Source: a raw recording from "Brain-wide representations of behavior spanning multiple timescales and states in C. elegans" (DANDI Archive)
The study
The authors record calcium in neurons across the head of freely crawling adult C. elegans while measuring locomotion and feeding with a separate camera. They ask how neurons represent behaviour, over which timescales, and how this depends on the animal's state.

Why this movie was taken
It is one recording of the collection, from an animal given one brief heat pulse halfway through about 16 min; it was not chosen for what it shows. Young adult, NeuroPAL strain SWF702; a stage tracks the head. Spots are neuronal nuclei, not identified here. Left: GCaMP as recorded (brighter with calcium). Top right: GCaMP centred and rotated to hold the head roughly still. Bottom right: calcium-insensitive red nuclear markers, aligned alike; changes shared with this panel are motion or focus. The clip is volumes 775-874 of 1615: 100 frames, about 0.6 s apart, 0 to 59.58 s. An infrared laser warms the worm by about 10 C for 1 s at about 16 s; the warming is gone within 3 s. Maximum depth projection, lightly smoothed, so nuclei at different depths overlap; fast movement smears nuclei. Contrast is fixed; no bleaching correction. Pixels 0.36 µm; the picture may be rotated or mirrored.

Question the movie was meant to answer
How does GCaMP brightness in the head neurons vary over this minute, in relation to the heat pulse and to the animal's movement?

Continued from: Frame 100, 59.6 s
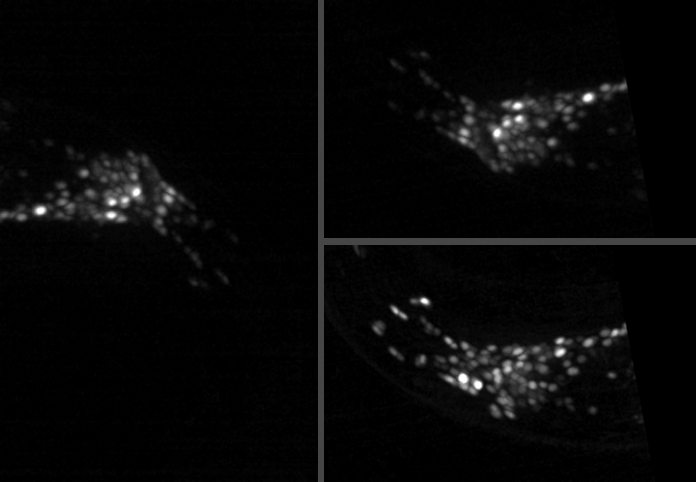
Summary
Head sensory neurons inform interneurons, which bias motor circuits toward forward crawling, reversal or turning; GCaMP in the nuclei reports calcium with a delay. The tracking record shows the worm reversing slowly at the start (0 to 11.5 s), with a row neuron, a trio behind the nerve-ring gap and an inner pair brightest. Within about a second of the heat pulse it began a faster reversal (16.3 to 22.9 s) and swung its neck through about 135 degrees by 18.7 s. GCaMP dipped across all nuclei for about a second, as warming itself dims it, then recovered. When the worm switched to forward crawling the pair, row and front trio neurons faded, while a dorsal-edge neuron rose from 26.5 s, peaked near 30 s and fell by 34.9 s. A brief reversal (34.3 to 36.7 s) with a moderate ventral bend and another forward run followed. In the last reversal (from 42.7 s) the front trio, row and ventral-edge neurons brightened again from about 44 to 50 s and stayed mostly bright. Probable pharyngeal nuclei stayed dim, with pumping almost absent even before the heat.

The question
Partly. The clearest GCaMP variation follows direction of travel. The front trio, row and inner-pair neurons were high in the first, heat-time and last reversals, low during forward crawling (about 28 to 34 s, and again to about 44 s), and changed far less in red. They did not follow single bends, although the brightest reach the display ceiling, which hides small changes. The dorsal-edge neuron did the opposite in the first forward run. The pulse was followed by faster backing, and other heated worms of this dataset also began reversals soon after theirs, so a thermal escape is likely, though this worm was already backing on and off. No brain-wide surge followed; the short global dip reflects temperature, and it hides any fast heat response. Overlapping nuclei, head roll and a single pulse limit the answer.

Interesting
1. The front trio, row and pair neurons fade after the heat-time reversal ends and recover over several seconds once the last one starts, the trio within about 2 s. In other work AVA rises at the start of backing and decays in forward crawling (PMC8439659), so they may be backward-circuit neurons. Fairly sure of the link to backing, unsure of identities. They also stayed bright from 11.5 to 16 s, when the worm only drifted backward, and responded little in the 2.4 s reversal. Test: identify them by NeuroPAL, track them in 3D as a GCaMP-to-red ratio, and correlate with velocity over the whole recording.

2. The dorsal-edge neuron's rise lies inside the first forward run, near its fastest part, but does not recur in the slower second run. It might report forward speed, a ventral nose bend, or the aftermath of an escape. Low to moderate confidence, because the head rolled. Test: regress its trace on velocity and head curvature, in heated and unheated worms.

3. A nucleus on the nose side of the gap stood out at 19 to 21 s, but it was nearly as bright before the heat and brighter near 52 s. A heat-evoked response is not supported here. Test: average temperature-corrected traces from identified thermosensory neurons across heated worms, against sham pulses.

